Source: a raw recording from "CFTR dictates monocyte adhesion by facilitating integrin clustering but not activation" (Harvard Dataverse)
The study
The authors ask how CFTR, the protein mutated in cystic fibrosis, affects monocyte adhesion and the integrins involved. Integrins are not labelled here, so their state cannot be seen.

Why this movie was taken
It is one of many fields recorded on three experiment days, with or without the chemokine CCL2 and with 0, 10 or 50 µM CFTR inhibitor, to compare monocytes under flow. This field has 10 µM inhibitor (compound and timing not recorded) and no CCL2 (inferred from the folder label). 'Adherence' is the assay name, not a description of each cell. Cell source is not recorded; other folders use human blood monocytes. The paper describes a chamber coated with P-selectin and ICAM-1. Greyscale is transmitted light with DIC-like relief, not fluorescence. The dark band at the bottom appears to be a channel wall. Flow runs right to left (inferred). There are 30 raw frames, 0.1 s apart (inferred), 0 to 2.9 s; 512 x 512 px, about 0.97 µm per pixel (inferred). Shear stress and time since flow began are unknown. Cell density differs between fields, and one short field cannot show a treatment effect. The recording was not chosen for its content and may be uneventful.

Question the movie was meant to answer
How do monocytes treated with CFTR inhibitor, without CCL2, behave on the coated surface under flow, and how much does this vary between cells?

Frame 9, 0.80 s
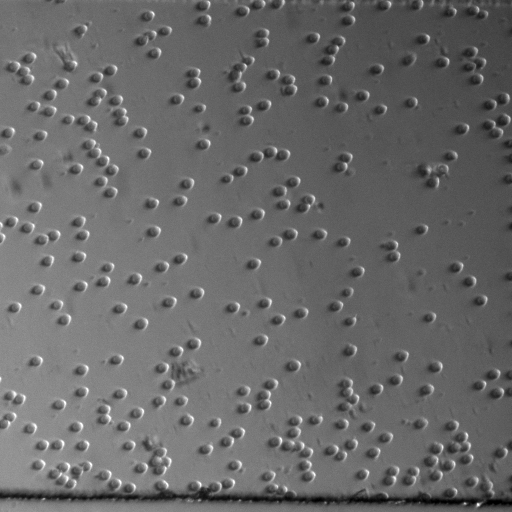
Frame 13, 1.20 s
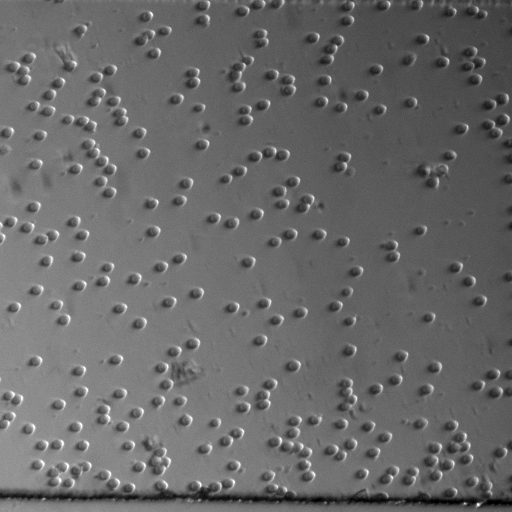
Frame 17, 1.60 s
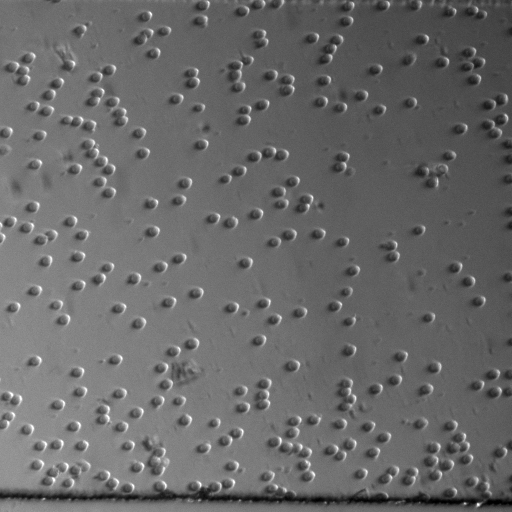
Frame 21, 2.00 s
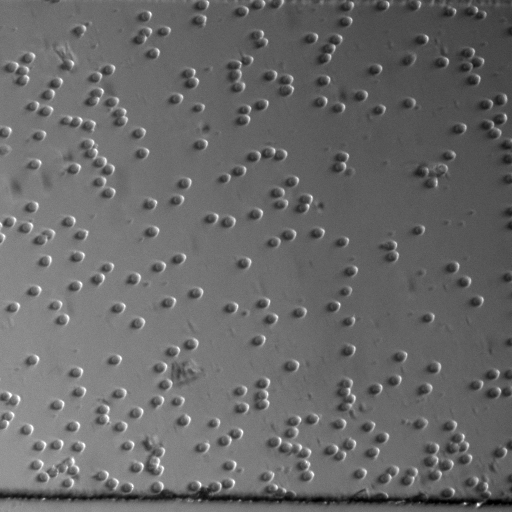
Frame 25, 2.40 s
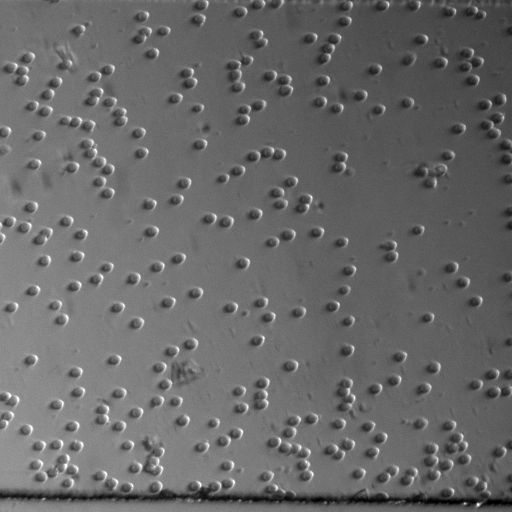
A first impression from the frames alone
After its slip, a cell creeps faster than before and slows over about a second. Seen: this cell creeps slowly until 0.80 s, jumps around 0.90 to 1.00 s, then keeps moving by steps that shrink through about 1.60 s and remain small to the end. By eye it ends about 13 µm from its start. Its speed just after the jump looks several times its speed before it. Simple replacement of one bond by an equal one would return it to its old pace. Inference: the slip may leave it on fewer bonds, or on a membrane tether that extends under load while new bonds recruit. Tethers are established in neutrophils on P-selectin but are not visible here.

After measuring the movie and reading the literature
Rolling monocyte slips, rounds up, briefly creeps faster
One rolling monocyte speeds up, slips about 3 µm, becomes rounder, and creeps 2 to 3 times faster than its starting pace for about half a second; across slips in six movies 44 of 66 show some faster motion afterwards, but the excess is small and is not significant once the movie that suggested it is left out.

The tests that came out against, or could not be run, come first. Outside the movie that suggested it, faster motion after a slip is not significant: 34 of 55 slips, p = 0.11 by sign and 0.21 by size. The largest slips show no excess, 11 of 18. Tracks played backwards give nearly the same tail, 0.39 against 0.33 px (p = 0.34). Tethers and bond number cannot be tested without labels, higher resolution or known shear.

The cell itself did what the reader saw. A monocyte rolling on an adhesive surface crept at 0.29 px per frame, slipped 3.35 px (about 3 µm), stepped 0.50, 0.69, 0.96 and 0.86 px, then settled to 0.43 and 0.31. Templates cut from the cell agree. The median of 155 cells does not jump, and synthetic slips, with or without exposure blur, leave no tail. Two details differ. It had already sped up to 0.77-0.79 px before slipping, and its later steps grew before they shrank. It was also drawn out before the slip and rounder at once after. That suggests a released load, but is inference; at most slips rounding is not clear.

Across six movies 44 of 66 slips are followed by faster motion, median 0.04 px per frame, p = 0.026; ten of the eleven in the main movie, eighteen of thirty-three in field 4. Compared with the baseline 0.3-0.5 s before the slip, speed remains raised for about 0.4 s, which does not meet the reader's refutation of a return within one frame; slip-free times in the same cells show nothing. But speed is also raised 0.2 s before the slip, in 42 of 66. Fast steps therefore cluster around slips. A small extra tail after them remains possible: in two of three selections the tail beat the quiet level more often forward than backward (Fisher p = 0.08 and 0.025, against 0.41).

The data are raw frames with no projection or averaging, so display cannot have made the jump. Excerpting matters: the cell was picked because it looked striking, 3 s cuts off many slips, 0.1 s sampling merges separate bond breaks, and several thresholds were tried.

Ordinary selectin rolling suffices. The nearest paper opened, PMC4928115, shows tether breaks causing microjumps in neutrophils, several within half a second adding up to one large jump. What is left is a modest monocyte example. The source paper could not be opened, so its silence is not established.

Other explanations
Shares are of this cell's main cause, all inferred; the first three overlap and cannot be separated here.
1. Fewer bonds after the slip, refilling in about 0.5 s: about 35%. For: 2.6-fold creep and recovery; at two thresholds the tail more often exceeds the quiet level in forward than in reversed tracks (27/32 against 10/17, Fisher p = 0.08; 13/14 against 3/7, p = 0.025), but 33/41 against 23/33 (p = 0.41) at the lowest. Against: equal speed just before the slip, near time symmetry.
2. Membrane tether extending under load: about 25%. For: known in neutrophils on P-selectin. Against: no tether visible at this scale; steps rise before they fall. Untested: needs labelled membrane.
3. Burst of several small bond failures around the largest one, or a less adhesive patch of cell or coating: about 35%. For: acceleration before the slip, rise and fall after, time symmetry. Against: the forward excess just named; tail doubling in 17 slips against halving in 7 of 66.
4. Tracking, exposure blur, shape change or stage artefact: under 5%.
5. CFTR inhibitor effect: not testable with one field per condition; slips occur without inhibitor too.

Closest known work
Nearest: PMC4928115 (opened). Neutrophils on P-selectin, 10 dyn/cm2; each visible tether break gives a microjump, displacement 1.7 ± 0.1 times larger in the first frame than in the next (n = 22); several breaks in about 0.5 s give one very large jump. Same: jump, clustered breaks, 100 ms timing. Differs: labelled neutrophils, no ICAM-1; no passage found comparing speed over 0.5 s after with the baseline before. Left as new: only a before/after average in monocytes, small and not significant outside the main movie.
PMC8230032 (passages): review; a break suddenly raises rolling velocity and the lost load is rebalanced on remaining tethers, the reader's idea; no monocyte post-slip average found.
PMC3656870 (passages): THP-1 on VCAM-1 by AFM; model in which speed falls as tether number rises.
PMC5349612 (passages): HL-60 on P-selectin; adhesive patches on the cell modulate rolling; supports the patch rival.
PMC8280113 (passages): tethers and slings of leukemic cells; no post-slip measure found.

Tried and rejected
Exponential fit on the cell (undetermined). First event searches with 2-38 slips: four of eight settings had an interval excluding zero and four did not (two of the four excluding zero had only 2 and 8 slips). An intermediate search gave 57 slips, p = 0.010, with main 9/9 and field 4 54% of 28. Lag by lag at 1 px, post minus mirrored pre was significant only at lag 4 (70%, p = 0.0008) and not at lags 2, 3, 5 (p = 0.42, 0.057, 0.34). At 1.5 px without the main movie: 27/40, sign p = 0.038, Wilcoxon p = 0.074. Several thresholds were tried with no correction for that. A second blurring cell (x 81, y 221) also creeps on after its slip but lies close to a neighbour. Not run: tether imaging, other shear stresses, higher frame rate, treatment comparison; the data cannot supply them.

